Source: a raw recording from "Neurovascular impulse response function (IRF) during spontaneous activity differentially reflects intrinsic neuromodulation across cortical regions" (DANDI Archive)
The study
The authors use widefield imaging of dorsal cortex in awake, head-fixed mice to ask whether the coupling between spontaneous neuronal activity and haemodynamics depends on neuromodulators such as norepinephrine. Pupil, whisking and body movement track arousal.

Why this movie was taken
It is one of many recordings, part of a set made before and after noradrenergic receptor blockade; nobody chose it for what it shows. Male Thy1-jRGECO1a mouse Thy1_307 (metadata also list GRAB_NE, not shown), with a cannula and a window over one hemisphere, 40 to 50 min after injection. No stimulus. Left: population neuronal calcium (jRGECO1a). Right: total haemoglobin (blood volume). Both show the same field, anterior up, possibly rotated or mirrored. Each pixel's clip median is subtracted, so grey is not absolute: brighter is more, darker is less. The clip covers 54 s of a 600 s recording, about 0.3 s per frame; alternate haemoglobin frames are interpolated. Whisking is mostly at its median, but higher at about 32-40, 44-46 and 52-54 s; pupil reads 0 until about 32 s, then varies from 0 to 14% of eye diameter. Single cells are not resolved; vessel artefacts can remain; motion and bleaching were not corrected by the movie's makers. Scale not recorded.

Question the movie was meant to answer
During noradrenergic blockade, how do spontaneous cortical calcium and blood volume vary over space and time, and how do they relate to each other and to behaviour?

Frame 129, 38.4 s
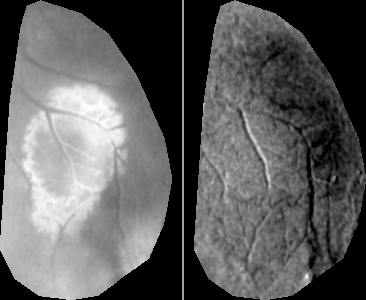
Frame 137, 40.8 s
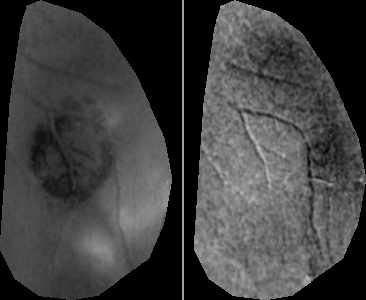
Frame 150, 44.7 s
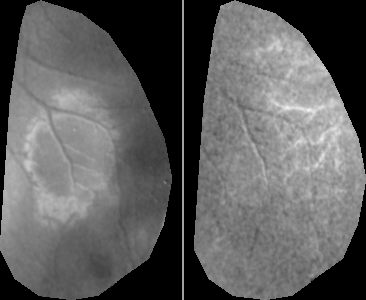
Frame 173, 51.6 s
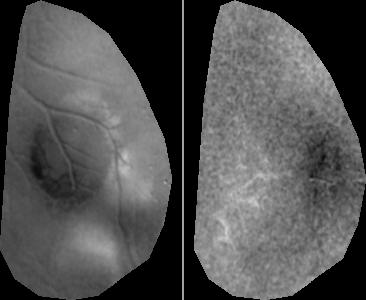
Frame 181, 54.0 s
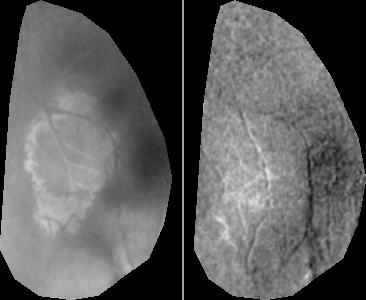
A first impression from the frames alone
Central and medial posterior vessels stay or become full during about 6 s of local neuronal quiet. Central calcium collapses by 45.6-45.9 s and the domain stays dark at 47.7, 49.2, 50.7 and 52.2 s. Over the same time total haemoglobin is at or above its median there, and fine medial and posterior branches stand out as full at 49.2-54.0 s, including 52.2 s, before the 53.1 s burst. Earlier, the 8.7-12.3 s silence was followed by drainage of the same territory within about 3 s. The vessels therefore fail to empty when local neurons go quiet, which is the opposite failure to the weak filling after 38.1 s. Possible causes are a very late answer to the 44.7 s burst, blood redirected from the constricted lateral territory, vasomotion, arousal-related vasodilation (for example cholinergic), or activity hidden by clipping inside the domain. The notes mention the full medial branch but not how it contradicts the earlier coupling.

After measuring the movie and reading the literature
Central vessels stop following neurons after whisking begins
In one of the five mouse recordings examined, blood volume in the central and inner cortex follows nerve-cell activity for about half a minute, then almost stops responding to both rises and falls from about when whisking begins, so the vessels stay moderately full through a later 6 s quiet spell; the cause is untested.

What could not be tested comes first: there is one transition in one 54 s excerpt, with no EEG, no oxy/deoxy signals and no access to the full 600 s. The cause is therefore open.

The mouse is under noradrenergic blockade and still for the first 32 s. Large calcium waves cross the cortex and blood volume follows: in the centre, a gamma kernel peaking about 2.4 s after the neurons gives r = 0.96. In 3 of 3 early quiet epochs the vessels drain at about 0.5-0.7 uM/s.

The first reader saw that this fails at 45.6-52.8 s, and that is correct: calcium averages -4.1% dF/F while haemoglobin averages +0.50 uM and never falls below +0.24. Three corrections follow. Filling is moderate (+0.7 uM in arteriole-like pixels, against +2.0 at 24-27 s). The straight bright vessels are motion edges, although the fine medial branch is not. And medial posterior cortex is hardly quiet.

The quiet spell is not special. Haemoglobin ramps from about 33 s and hardly answers the large 38 s burst either. Detrended gain falls from 0.35 to 0.045, with predicted swings still large. No kernel in the grid gives a positive fit after 31 s. 'Failure to fill' and 'failure to empty' are thus one thing: central blood volume has nearly stopped following neurons. The loss is regional but graded: 63 of 86 medial parcels and 16 of 50 lateral ones fall below r 0.3, and lateral cortex with its own kernel keeps r 0.94, although one 12 s window there is poor.

It coincides with whisking at 32-40 s, but the other movies limit that reading: 0 of 4 repeats the full pattern. Another mouse keeps central coupling through a similar whisk bout, loses it after a weaker one only in a window with small swings, and in its other recording weakens without whisking. The aroused baseline of this mouse stays coupled, with a faster kernel. I withdraw my earlier claim that baseline was a second case.

Stronger neuron-blood correlation in NREM than awake rest is established (PMC7758068), and the dataset's abstract reports kernel failure in high arousal. What remains new is a single, regionally restricted case under blockade. Incomplete block, cholinergic tone, blood redistribution or slow vasomotion could each produce it. Median subtraction, smoothing and interpolation cannot; choice of excerpt and of the 31 s split could exaggerate it. I call the pattern real, an arousal cause slightly less likely than not, and the 'vessels fail to empty' reading incomplete.

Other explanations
1. Late answer to the 44.7 s burst: kernel predicts a fall, ramp starts near 33 s, best lag from 0-12 s gives r -0.07. About 5%.
2. Blood redirected from lateral cortex: lateral Hb is low (-0.66) while the centre is high, but it peaks at 43-45 s during the central ramp. Not excluded, about 10%.
3. Slow vasomotion or a vasodilator (e.g. cholinergic) adding to and partly cancelling the neural response: fits the ramp, and detrending restores r to 0.49 but not gain. No ACh signal. About 25%, compatible with the main account.
4. Drive from elsewhere: smoothed anterior-lateral calcium correlates 0.91 with central Hb after 31 s, but it is the best of all parcels over 23 s. About 10%.
5. Ordinary instability of short-window coupling: other movies also show low 12 s windows (other6 0.03-0.08, other3 -0.75, other2 -0.85), but there predicted SD is 0.2-0.6, against 1.7-2.6 here. About 15%.
6. Motion: explains straight lines; parenchyma is +0.12 to +0.35 at 45-54 s. Under 5%.
7. Reflectance drift: may add to the ramp, cannot abolish oscillations. About 10% for the ramp only.
8. Incomplete or changing noradrenergic block: not testable here.
9. Clipping or misleading central calcium: saturation about 0.1%, same domain coupled before. About 5%.
(Not mutually exclusive.)

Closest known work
Nearest opened: PMC7758068 (Turner 2020; passages): Hb swings and neuron-Hb correlation are larger in NREM than awake rest (MUA peak 0.44 against 0.24). Same: large coupled swings, then small poorly coupled ones. Left as new: a medial-central loss with lateral coupling kept, under noradrenergic blockade, in one event; state is not scored here.
PMC4922613 (Pisauro 2016; opened): haemodynamics as local plus global pupil-linked component. Differs: global, visual cortex.
PMC10592480 (Shahsavarani 2023; opened): same indicator, state-dependent correlations; differs: neural events followed by HbT in almost all regions.
PMC11209646 and PMC7556878: search abstracts only, not opened; regional arousal coupling, and nNOS control of arteries.

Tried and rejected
Kernel explanation of late filling, longer lags, refitted kernel: all fail. Tripled-noise null: 1st percentile r 0.60 against -0.26 observed. Maximal dilation: rejected, filling is moderate. Motion as cause of the fine branch: rejected.
Withdrawn: my first use of the same-mouse baseline (gain 0.08) as a second case of arousal decoupling. It came from imposing the main movie's slow kernel; with its own kernel baseline central r is 0.82.
Counter-measurements: lateral cortex also has one poor window (34-46 s, r 0.02) and 16 of 50 lateral parcels fall below r 0.3 with the central kernel.
Could the display have produced it? Median subtraction is a constant per pixel and cannot change correlation or gain; haemoglobin interpolation (0.6 s sampling) and smoothing act equally before and after 31 s; the pattern is in parcels as well as ROI means. The 54 s excerpt and the ~31 s split are a real selection risk: the split was suggested by the data.

